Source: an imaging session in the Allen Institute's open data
# Inhibition in the visual cortex of a mouse that keeps drifting off task

This mouse was learning to lick for water whenever a striped pattern turned, and most of the time it did not. It sat still, let ten changes pass, received a free drop, often worked for a while and lapsed again. The hour therefore holds 19 repeats of an unplanned experiment on how cortical inhibition changes when an idle animal is roused.

The inhibitory neurons of its primary visual cortex (V1) partly divided the work by depth. Many cells in the middle of the imaged column switched on after a drop and stayed raised for about half a minute, or longer if the mouse kept working. A small group, commonest near the surface, did the opposite and built up as the animal settled. The deepest cells reported the stimulus whether or not the mouse responded. And about two seconds after an ignored change, the whole column often broke into a brief rhythm of four beats per second.

## The circuit and the experiment

Cortical inhibition comes from several families of neurons. From other work, parvalbumin (PV) cells inhibit the bodies of excitatory cells, and somatostatin (SST) cells inhibit their dendrites. VIP cells mainly inhibit SST cells, which releases excitatory cells during arousal. Lamp5 cells, including the neurogliaform cells of layer 1, spread slow inhibition over the outermost dendrites. Here all these families carried the same calcium indicator, jGCaMP8s, so any family name given to a recorded cell below is a guess.

The animal was a female aged four and a half months. Eight planes, each 400 µm across, were imaged 10.7 times a second from 26 to 301 µm deep, spanning roughly layers 1 to 3. They held 804 inhibitory cell bodies once likely duplicates were set aside. Activity is given as the percentage rise in fluorescence over baseline (ΔF/F), and differences in it as points. The neuropil, the mesh of inhibitory axons and dendrites between the cells, supplied a second, pooled signal.

At this early training stage a stationary grating stays on the screen and turns by 90° at unpredictable times, typically every 9 s. There were four gratings, two vertical and two horizontal by the usual convention for their angles. Of 347 changes, 24 came with free water: the first five, and 19 that each followed ten misses in a row. The mouse earned water on 59 of the other 323 (18%), licking after a median of 0.63 s. Spontaneous licking would have caught about 3%.

Success came in runs. The mouse caught 47% of changes that followed a success or a free drop, but only 3 of 108 that followed five or more misses. Directly after the 19 rousing drops it caught 7. On 153 missed changes it neither licked nor moved the wheel, and these give the cleanest view of vision alone. No pupil or gaze measurement was available, so arousal is inferred from behaviour.

## 1. A drop of water rouses the mouse and shifts inhibition for half a minute

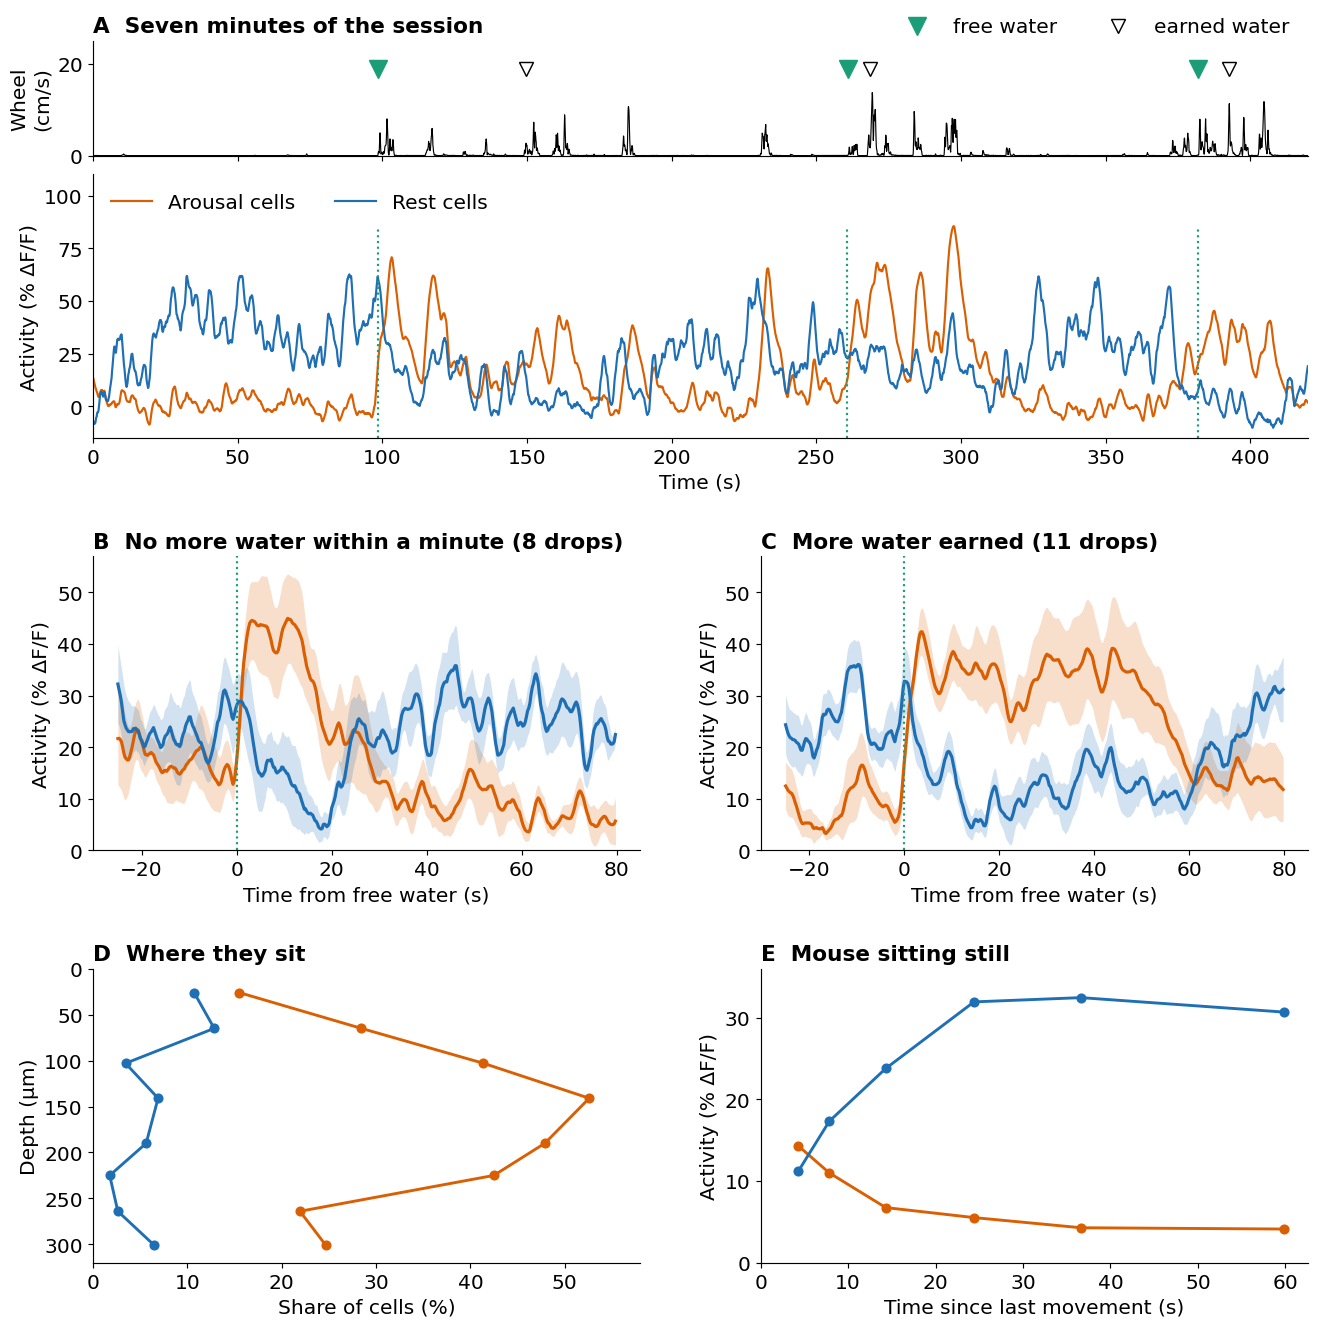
Between 5 and 30 s after a free drop, 263 cells (33%) were reliably more active than before it, and 49 (6%) were less active. I call these arousal cells and rest cells, although they are two ends of a continuum. On drops not used to pick them, arousal cells rose from 12% to 33% ΔF/F and rest cells fell from 24% to 12%. The rise appeared after 16 of the 19 drops and the fall after 15.

How long the shift lasted depended on what the mouse did next. After the 8 drops with no more water in the following minute, both groups returned within about 30 s (panel B; shading in the figures is the standard error). After the other 11 the mouse kept moving and earning, and the shift held for about a minute (panel C).

The groups favoured different depths (panel D). Arousal cells made up 47% of the population between 141 and 225 µm, but only 15% in the top plane. Rest cells made up 12% of the top two planes, nominally layer 1, and 4% of the planes below.

The shift was more than a rebound from a long lull, since an unrewarded sixth miss moved each group by only 1 or 2 points. Nor were rest cells dimmed by something in the surrounding tissue, because their neuropil brightened while they faded. Much of the shift did go with movement. The mouse moved or licked for 27% of the time after a drop, against 8% before. During still moments alone, arousal cells went from 7% to 16%, and rest cells from 26% to 13%. But those moments came sooner after a movement, and allowing for that halves both changes.

Reward is known to recruit VIP cells across the cortex (Szadai et al., 2022). Interneuron subtypes also differ in whether they prefer alert or resting states, in step with their acetylcholine receptors, and some PV, SST and Lamp5 subtypes are most active at rest (Bugeon et al., 2022). A plausible mechanism is a wave of acetylcholine or noradrenaline that excites some interneurons and suppresses others. My guess is that arousal cells include many VIP cells and that the superficial rest cells include Lamp5 cells.

The balance between the groups was a weak guide to behaviour. The mouse caught 25% of changes in the quarter of trials most tilted towards arousal cells, and 7% in the opposite quarter. Time since the last reward predicted success much better, and the two groups added almost nothing to the animal's recent behaviour. Nothing here shows that they control engagement.

## 2. Movement recruits most cells, and rest takes 20 seconds to set in

The mouse ran faster than 5 cm/s for only 114 s in total, mostly in spurts of about a second. During that time 86% of cells were more active than in stillness and fewer than 3% were less active. The median cell gained 30 points. Arousal cells gained 52 and rest cells only 2. Each cell's gain was a lasting trait, correlating at 0.78 between the first 20 minutes and the remainder.

Locomotion itself was unnecessary. Licking and rocking the wheel recruited 82% of cells by a median of 18 points, and the same cells led (correlation 0.76). Most of the effect of running therefore probably comes from a general signal that accompanies any action.

After movement stopped, the circuit kept changing (panel E above). Rest cells stood at 11% ΔF/F after 3 to 6 s of stillness, 23% after 10 to 20 s, and about 30% after 20 s, where they levelled off. Arousal cells sank from 15% to about 5% over the same span. Lingering calcium could contribute to that decline, but it cannot produce a slow climb. Rest cells are probably being released gradually, as neuromodulator levels fall or as other interneurons stop inhibiting them.

## 3. An ignored change is often followed by a 4 Hz rhythm

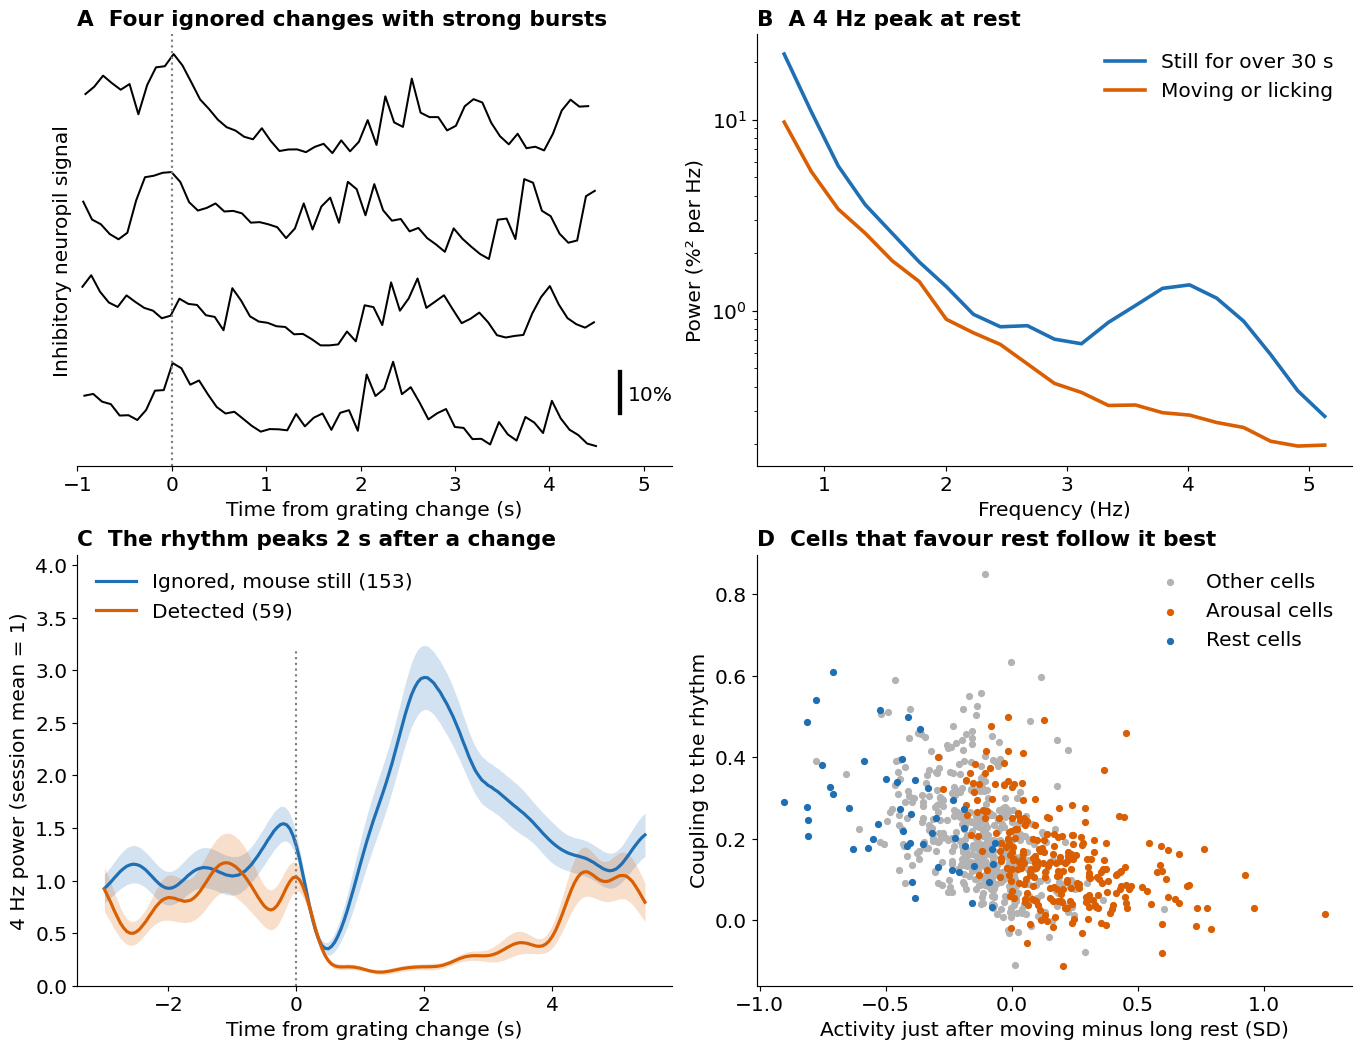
At rest the inhibitory neuropil repeatedly broke into a rhythm peaking at 3.9 Hz. There were 342 bursts in the hour. Each lasted about a second, or four cycles, and swung the fluorescence by about 6%. Bursts filled 18% of the time once the mouse had been still for 30 s, and 0.1% of the time when it was moving or licking. All eight depths beat together, within about 15° of phase.

Grating changes set the timing of many bursts. When the mouse stayed still, a change first interrupted the rhythm and then brought it back more strongly (panel C). A burst occurred 1 to 3 s after 70% of these changes, compared with 33% for an equal window beforehand. The typical burst began at 1.6 s. Power at the rhythm's frequency rose 2.3-fold and peaked at 2 s, whereas equally still periods without a change showed no rise. The individual beats were not locked to the change, so the stimulus seems to permit the rhythm without pacing it.

These bursts came during a trough in overall activity. Between 2 and 3 s after the change the average cell had dropped from 12% to 7% ΔF/F, whether or not a burst occurred.

Cells took part unequally. The more a cell preferred long rest to the seconds just after movement, the more closely it followed the beat (rank correlation 0.54, panel D). On a scale where 1 is perfect following, rest cells scored 0.24 and arousal cells 0.13. The relation held when depth, size and brightness were allowed for. Bugeon et al. (2022) found a similar relation across subtypes, with imaging too slow to establish the rhythm's frequency.

An artefact is unlikely. The planes were scanned at slightly different instants, and their delays fit a true 4 Hz wave, not a faster heartbeat misread by slow sampling. The beats rose faster than they fell, as calcium does. They also had the same sign in 97% of cells (87% after the harshest allowance for neuropil), whereas tissue motion should brighten some cells and dim others.

This is probably the 3–5 Hz, alpha-like rhythm known from electrical recordings in mouse V1. Visual stimuli can evoke it, it reduces the responsiveness of cortical neurons (Einstein et al., 2017), and it has been tied to the loop between thalamus and cortex (Nestvogel and McCormick, 2022). My guess is that thalamic cells hyperpolarise as the visual response fades and slip into rhythmic bursting, unless arousal keeps them depolarised.

The rhythm did not explain the misses. Only 2 of the 59 detected changes were followed by a burst, but the mouse was licking by then. Its strength before a change did not predict detection.

## 4. Deep cells report changes that the mouse ignores

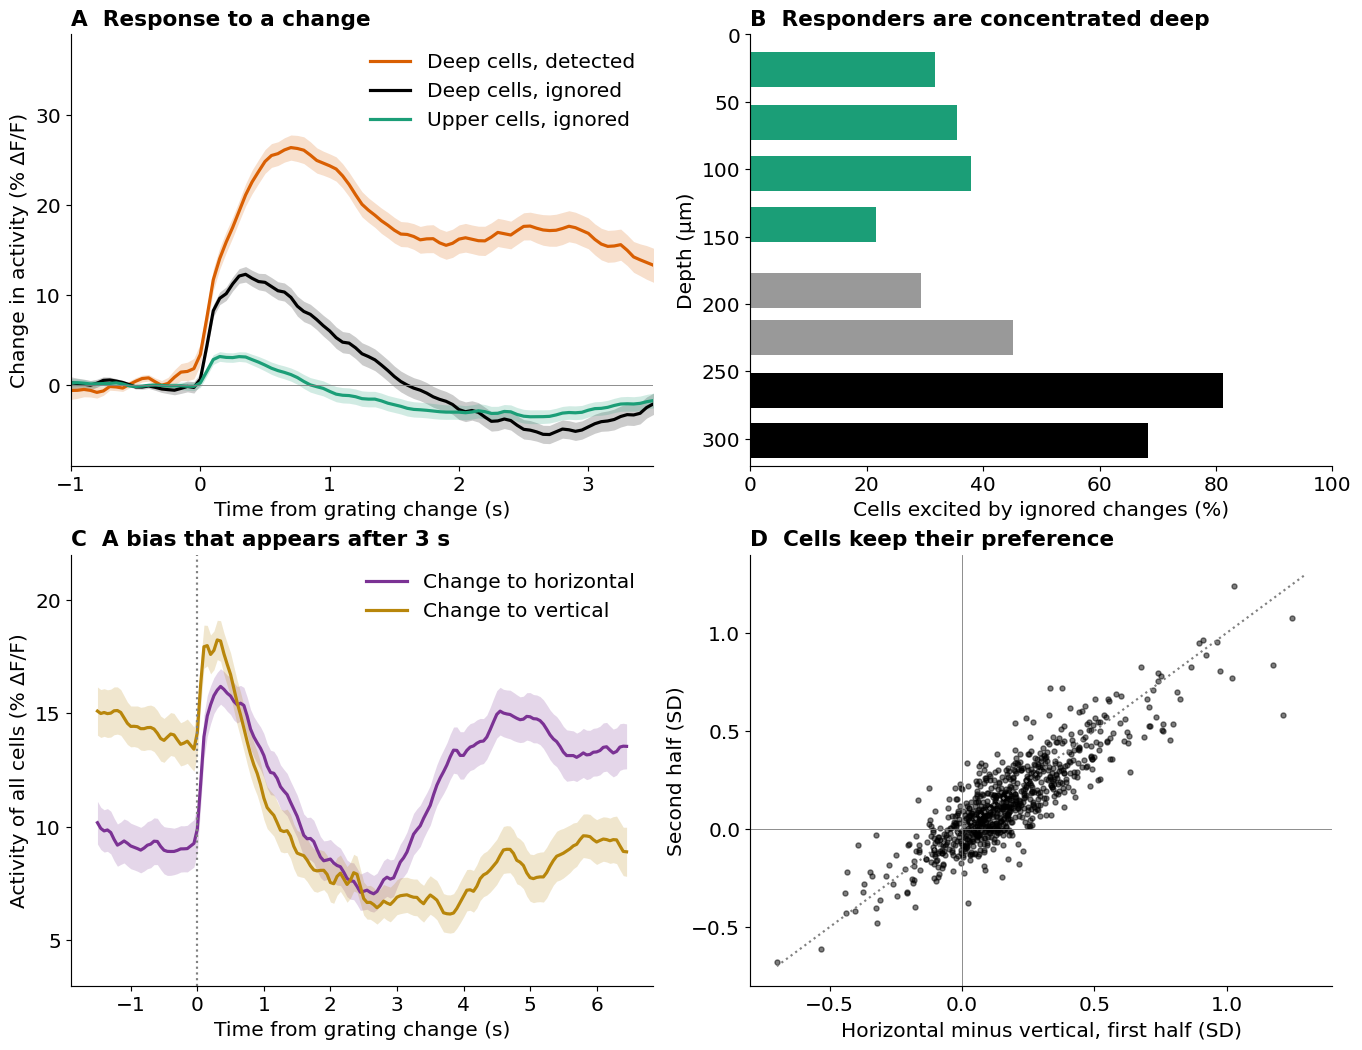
With the mouse motionless, a change excited 44% of cells and suppressed 11%. Responders were concentrated at the bottom of the column (panels A and B). At 264 and 301 µm, 76% of cells were excited and the average cell gained 11 points. Above 150 µm, 32% were excited and the average gain was 2 points. The contrast survived the harshest allowance for neuropil, at 66% against 24%.

The strongest visual cells were largely separate from the arousal cells. Of the 81 cells in the top tenth for change responses, only 6 were arousal cells, where chance would give about 26. Deep cells also responded equally after short and long rest, by 10 and 11 points. They were not purely visual, however, since running raised them by a median of 23 points. My guess is that they include PV and SST cells driven by layer 4 and by nearby excitatory neurons.

The first 0.7 s of population activity identified which of the four gratings had appeared on 92% of missed changes and 92% of detected ones, judged on held-out trials. Knowing only the previous grating would allow about 50%. The misses were evidently not failures of the stimulus to reach V1.

Detected changes did evoke more activity. Deep cells responded about 3 points more in the first quarter second, and twice as much by 0.3 to 0.7 s (23 against 11), when the wheel was starting to move. On the 43 detections with the wheel initially still, their first 0.15 s of response matched that on ignored changes, at about 9 points. The extra activity is most simply read as the start of action and arousal.

## 5. A stationary grating sets a lasting, uneven level of inhibition

The cells kept signalling the grating long after the change, and their summed activity followed an unexpected course (panel C). From different starting levels, left by the previous grating, horizontal and vertical gratings drove the population to similar peaks and then into the same trough. At about 3 s, as the rhythm waned, they parted. Activity recovered under horizontal gratings and stayed low under vertical ones, averaging 13% against 8% ΔF/F between 3 and 5.5 s.

In this late period 362 cells preferred horizontal and only 42 preferred vertical. The bias appeared at every depth, on trials with and without movement, and after the harshest allowance for neuropil (305 cells against 47). It was undiminished at 8 to 12 s and smaller after that. The pattern across cells gave away the orientation on all 347 changes, and on 99% even during the trough.

Preferences were very stable (panel D). They correlated at 0.87 between the two half hours. Of 251 cells with a clear preference in the first half, 250 kept its sign in the second, including all 17 that preferred vertical.

This need not be orientation tuning in the classical sense. About half the cells (49%) also distinguished two gratings of the same orientation, which were rotated by 180° and presumably differed in where their light and dark bars fell. For the horizontal pair, that preference changed gradually across the imaged field (correlation with position 0.24), as a map of visual space would predict. Interneurons are known to pool input from many neighbours. They probably inherit whatever this small patch of cortex sees. The horizontal bias may thus belong to this patch and this direction of gaze. One guess for its delay is that the trough masks the steady input.

## 6. Activity is dense and shared

These cells were not sparse. The median cell produced about 0.9 inferred calcium events per second, and 42% of cells had at least one in a typical second. Activity was still uneven, with the busiest tenth of cells in each second supplying 59% of the total. Large surges lasted about 2 s, so they probably reflect sustained firing. The median cell showed 1.4 a minute, but detection depended on noise, and the most cleanly recorded quarter showed about 4.

Superficial cells were the most episodic. The skewness of activity, a measure of how far rare peaks dominate it, fell from 1.8 in the top plane to 0.5 in the deepest. Noise nearly doubled over that range and could account for part of the trend.

Cells also tended to rise and fall together. From second to second, 89% of pairs were positively correlated, with a median of 0.24 (0.16 in stillness), and a single shared pattern carried 29% of the variance. Common excitatory and neuromodulatory input is the likely cause. The slow opposition between arousal cells and rest cells rides on this common drive, and from second to second the two groups were barely anticorrelated (about −0.1).

## 7. Inhibitory activity surged when the grating was removed

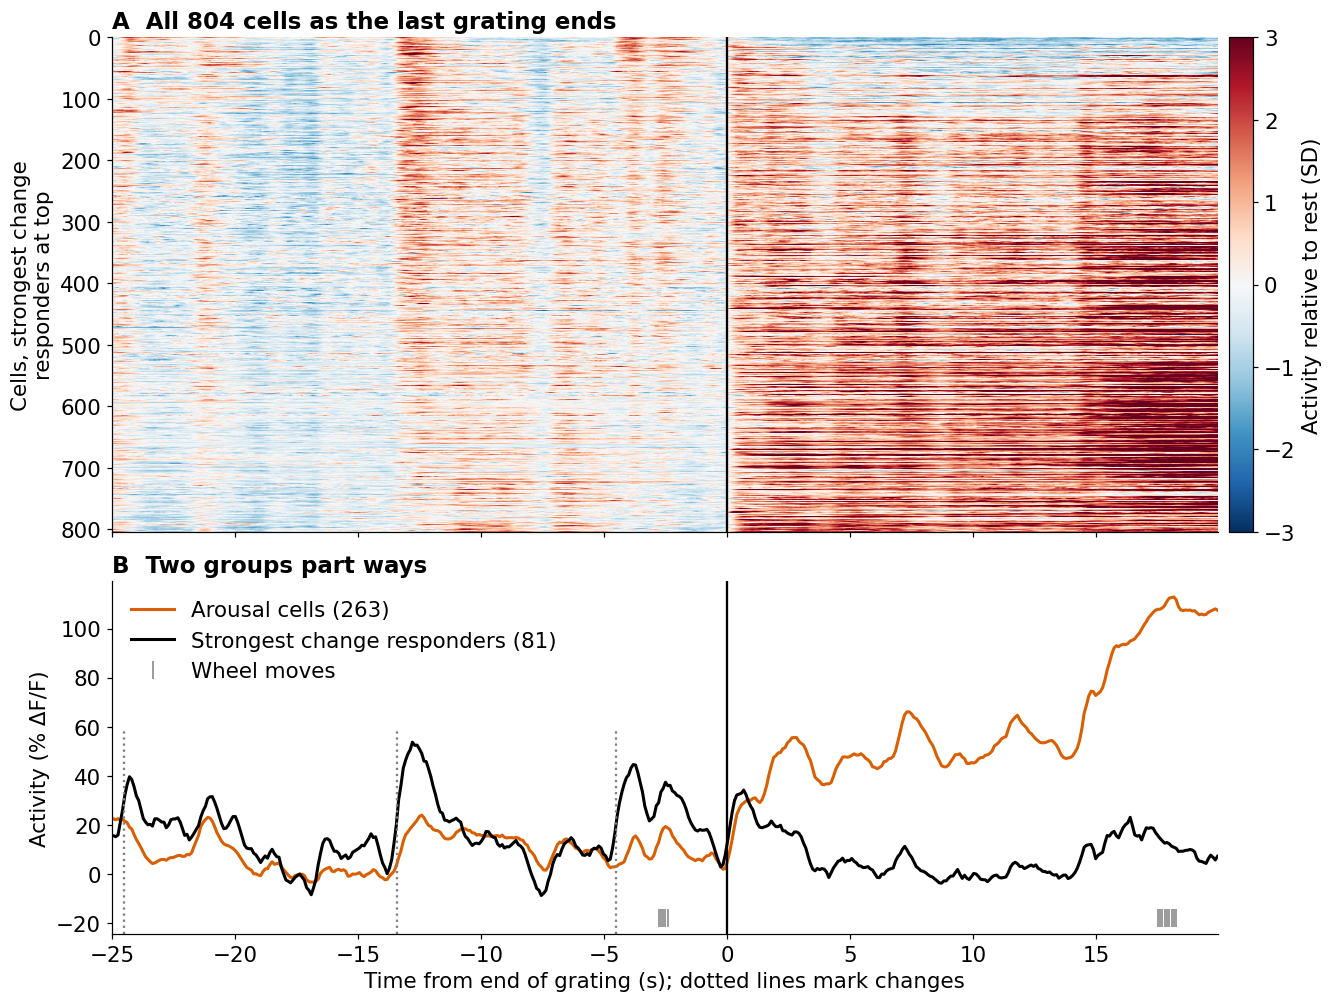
When the last grating ended, presumably leaving a grey screen, the population surged without any movement of the wheel. Over a 12 s stretch, mean activity was 39% ΔF/F. That compares with 11% in ordinary stillness and 45% during running. No still stretch of that length in the preceding hour had exceeded 24%.

Arousal cells went from their usual 8% at rest to about 50%, and doubled again shortly before the wheel next moved. Rest cells rose too, from 23% to 37%, unlike after a drop. The strongest change responders went the other way, from 14% to 4%. Across all cells, the more a cell responded to grating changes, the less it gained when the grating vanished (rank correlation −0.43).

High-contrast gratings are known to suppress VIP cells, and SST cells have the complementary contrast preference (Millman et al., 2020). One guess is that grating-driven interneurons had been holding the arousal cells down, and that removing the stimulus released them.

This happened only once, however, and the 20 s before the first grating, when the mouse was moving, showed only half of the pattern. The strongest change responders were again near baseline, although movement raised them to about 40% during the task, so they seem to need the grating. But arousal cells were no higher than movement usually made them. The surge may therefore be a rebound after long stimulation, or a startle, and not the normal state under a blank screen.

## What this session suggests

In this one mouse, inhibition in V1 followed several clocks at once. Deep cells marked each change within a fraction of a second. In stillness a trough and often a 4 Hz burst followed over the next three seconds, and then a steady level that depended on the pattern. Beneath these events, arousal cells and rest cells traded places over 20 to 30 s as the animal settled. The stimulus remained legible throughout, so what the idle animal lacked was probably the readiness to act on it. Molecular identification of these same cells would test the central guess, that the rest cells, arousal cells and deep responders draw on different interneuron families.

